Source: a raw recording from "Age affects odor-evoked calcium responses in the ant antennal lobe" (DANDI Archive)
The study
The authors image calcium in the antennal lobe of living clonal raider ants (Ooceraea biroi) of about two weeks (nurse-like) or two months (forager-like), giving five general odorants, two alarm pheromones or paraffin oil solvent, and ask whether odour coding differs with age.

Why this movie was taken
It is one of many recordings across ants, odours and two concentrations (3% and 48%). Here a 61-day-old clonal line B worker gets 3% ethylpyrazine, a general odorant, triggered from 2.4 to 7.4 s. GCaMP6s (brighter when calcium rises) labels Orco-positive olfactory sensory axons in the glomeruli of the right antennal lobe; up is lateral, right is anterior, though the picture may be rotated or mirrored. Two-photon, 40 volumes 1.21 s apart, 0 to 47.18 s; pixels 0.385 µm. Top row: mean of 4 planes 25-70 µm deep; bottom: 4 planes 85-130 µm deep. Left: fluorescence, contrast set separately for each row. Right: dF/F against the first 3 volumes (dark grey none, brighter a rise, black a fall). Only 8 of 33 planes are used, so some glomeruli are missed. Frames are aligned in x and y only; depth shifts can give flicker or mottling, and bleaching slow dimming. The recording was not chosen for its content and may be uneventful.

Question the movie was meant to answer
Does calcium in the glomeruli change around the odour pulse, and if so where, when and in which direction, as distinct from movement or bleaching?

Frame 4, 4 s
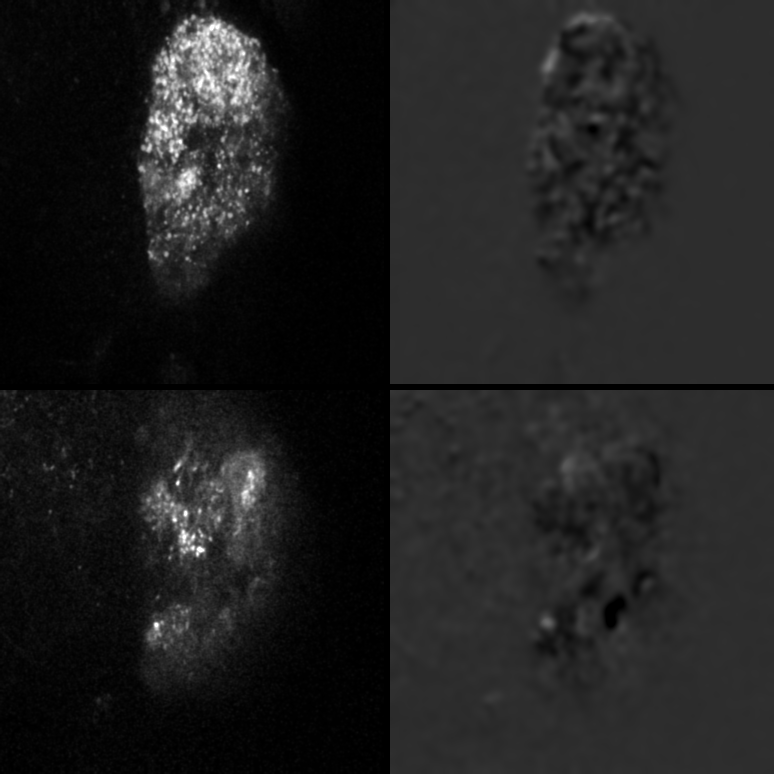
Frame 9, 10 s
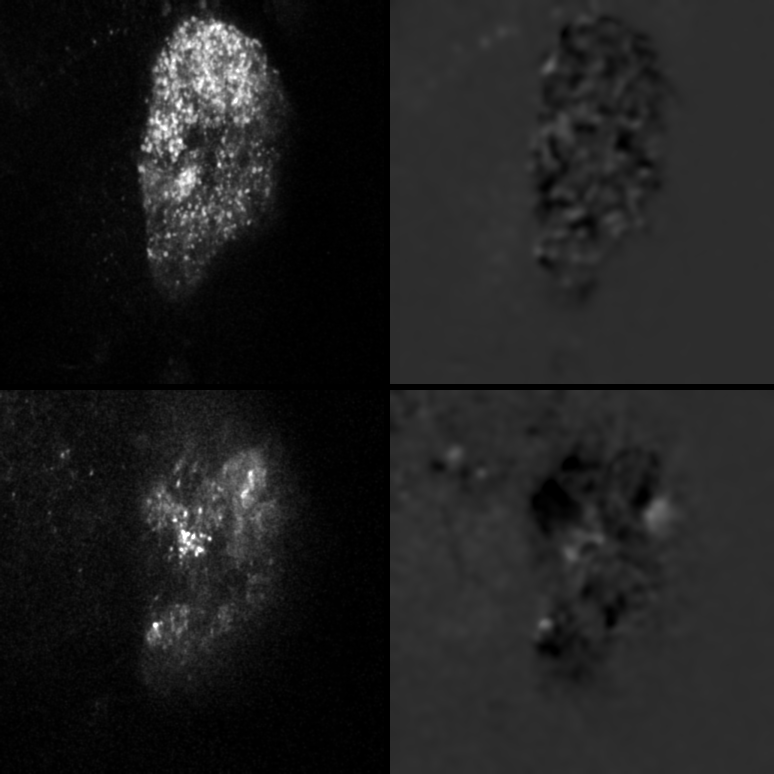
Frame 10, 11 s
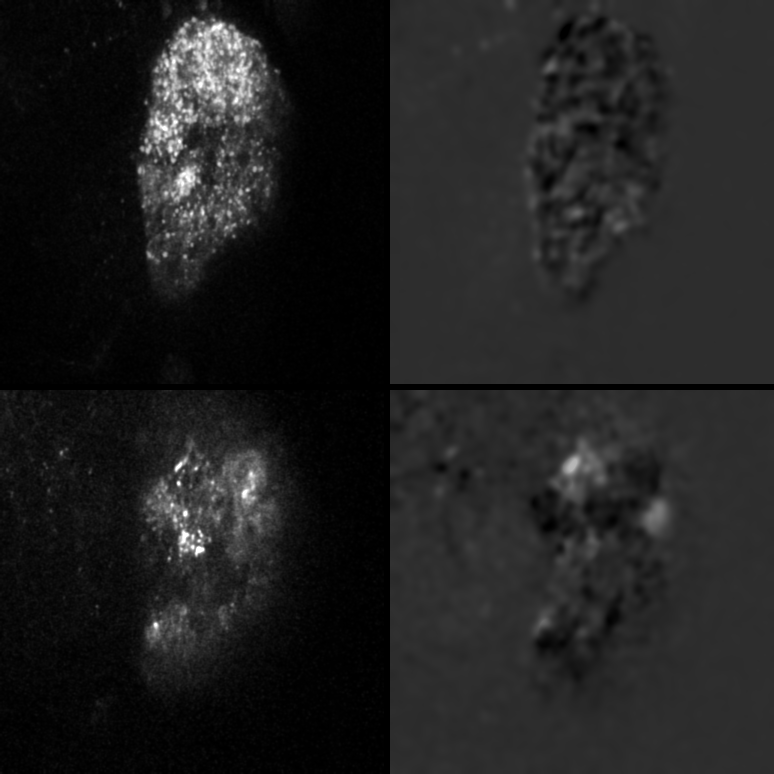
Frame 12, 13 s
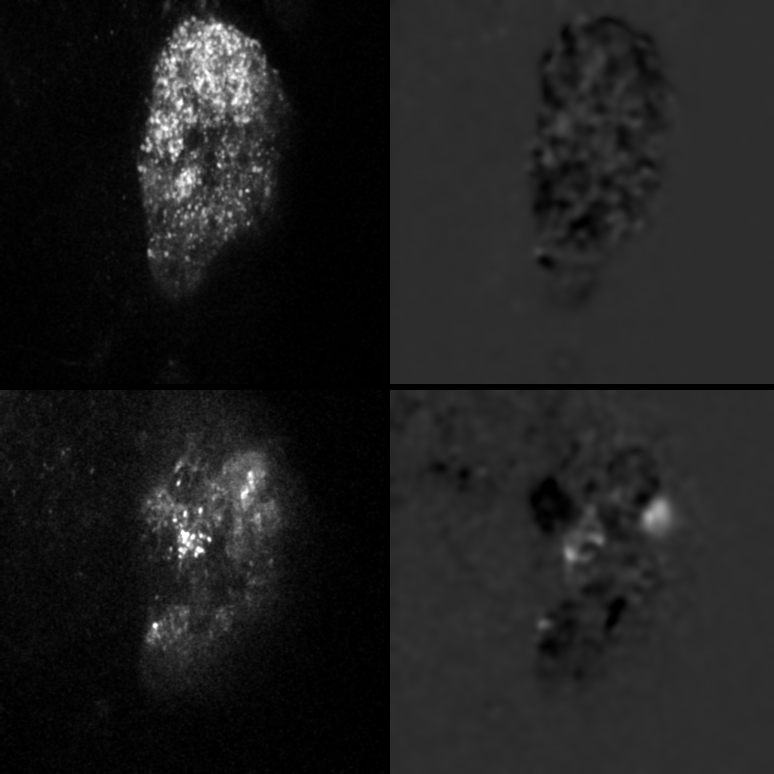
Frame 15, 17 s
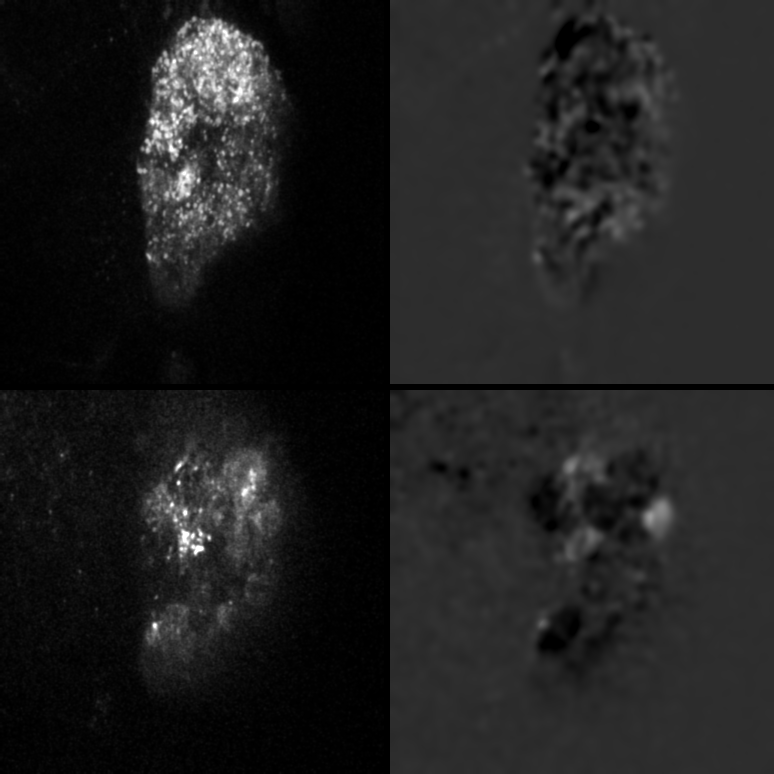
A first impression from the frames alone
A single glomerulus begins its calcium rise only after the triggered ethylpyrazine pulse ends. Seen: the patch is at baseline at 7 s, faint at 8 s, clear at 10-11 s and brightest around 12-15 s, although the trigger ran from 2.4 to 7.4 s. It keeps its place and shape while neighbouring tissue swings in and out of view. My notes report the same timing in this ant's second ethylpyrazine trial and none with propionic acid. Known: receptor-Orco transduction in insects is far faster than 6 s. Inference: either the odour arrives late at the antenna, or these terminals respond to odour removal, for example by release from presynaptic inhibition. Only the second would be new physiology.

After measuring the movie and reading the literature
Late ant odour response probably reflects delivery delay
One spot in an ant's smell centre brightens several seconds after an odour trigger, but three other recordings of the same odour and one of another odour show a similar lag, so slow odour arrival is likelier than a response to the odour ending, although odour at the antenna was not measured.

Said first: the tests that would decide between odour arrival and odour removal, measuring odour at the antenna and varying pulse length, cannot be run on these files, and no paraffin-oil movie was available.

What is seen. A compact patch at the anterior edge of the deep antennal lobe is flat through frame 7 (7.3 s), rises from frame 8 (8.5 s) and reaches about twice baseline near 12-13 s. None of 328 other deep-row discs matches it. It recurs in the same ant's second trial and a similar late patch occurs in two further ants, so 4 of 4 ethylpyrazine movies; at its site nothing rises with propionic acid in 1 of 1 movie. An odour-evoked calcium rise in a glomerulus is the natural reading. Whether it is the same glomerulus across ants is unknown.

What is not established. "Only after the pulse ends" is firmer than the data. The fitted start in this movie is 7.7 s with an exponential rise but 6.7 s with a ramp. Across the four ethylpyrazine movies the ramp start is before 7.4 s in all four and the exponential start in three, with wide intervals. Scan time within each volume adds uncertainty of up to about a second.

Cause. The paper's Methods describe a 3 s delay before air passes through the vial, a 5 s duration, a baseline of frames 1-5 because responses are typically not yet seen, and a peak window of frames 9-14. If the delay follows the trigger, odour air starts near 5.4-6 s, and rises of about 5 s in three of four ethylpyrazine movies fit; this is inference, since the 3 s may be the pre-stimulus lag alone. Two of four alarm-pheromone patches, at 48% in a young ant, also start near 7.1-7.5 s.

Measurements against a uniform delay: one ethylpyrazine ant has a ramp start of 4.2 s and an 11 s rise, and two alarm patches start at 9.2 and 10.9 s. Thirteen grid discs in three of twelve panels met the early-and-sustained criterion; I attribute them to mottling and motion but did not prove it. Some latency diversity may therefore be real.

Odour removal has little support: starts fall mostly before the nominal end, and no preceding dip was seen (-0.025), although a small one would be missed. Such OFF responses are already common in fly sensory axons. The finding is ordinary; delivery delay is likely but untested.

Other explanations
(1) Response to odour removal (OFF or release from presynaptic inhibition), about 3%. For: first raised frame follows 7.4 s; exponential start 7.7 s in the main movie. Against: starts mostly fitted before 7.4 s; no dip seen beforehand (mean of frames 4-6 against 1-3 is -0.025), though a dip of a few per cent would be missed. Mechanism untested. (2) Slow build-up at low concentration, or slower glomeruli, about 13%. For: ramp start 4.2 s and 11 s rise in one ethylpyrazine ant; two alarm patches at 9-11 s. Against: 48% alarm pheromone is no earlier than 3% ethylpyrazine. It may coexist with delivery delay. (3) Depth motion, about 2%: disfavoured by fixed place, repeat in a second trial, flat surround, absence with propionic acid; motion does occur near 7-8.5 s in that movie. (4) Valve or solvent response, about 2%: absent in 1 of 1 propionic acid movie; the paper says each ant first showed a constant signal to paraffin oil; the oil control could not be run here.

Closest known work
Nearest: PMC11265976 (opened), same data and rig, states the delay and late analysis window; left over is only a rough latency for one patch. PMC5960692, Drosophila (opened): ORN-axon calcium with on, off and prolonged classes, off a median 44%; so axonal OFF responses are known; differs in species and 10 s pulses. PMC5696509 (opened, one passage): dynamics of fly sensory neurons depend on odour and neuron (from its abstract). Not opened: PMC4994068 (presynaptic GABA receptors in fly OSNs), PMC2841603 (Camponotus calcium imaging). The predecessor imaging paper was not in the open collection.

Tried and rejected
Motion, saturation and dF/F scaling as causes: disfavoured; in a check the centroid wanders about 3 px in frames 9-17 and up to about 14 px by frame 39. Search for early responders on a disc grid: 0 early-and-sustained discs in 9 of 12 panels (one, the second ethylpyrazine trial's deep row, is uninformative for maxima, since some discs gave undefined values); 13 such discs in the other three: 3 touching each other in the main deep row at about (235, 155), and 9 shallow plus 1 deep in one other ant. Those listed lie in flickering or mottled tissue, so motion is my inference, not a test, and early responders are not excluded. Propionic acid rises at 7.3 s not counted: they flicker or lie outside the main lobe. Alarm patch (142,170) jumps in one frame at 12.1 s and is doubtful. Averaging four planes per row, skipping 25 planes, x-y alignment and smoothing could hide or dilute earlier glomeruli or blend neighbours; they are unlikely to create a patch repeated in 4 of 4 ethylpyrazine movies, but do limit timing to about 1 s.

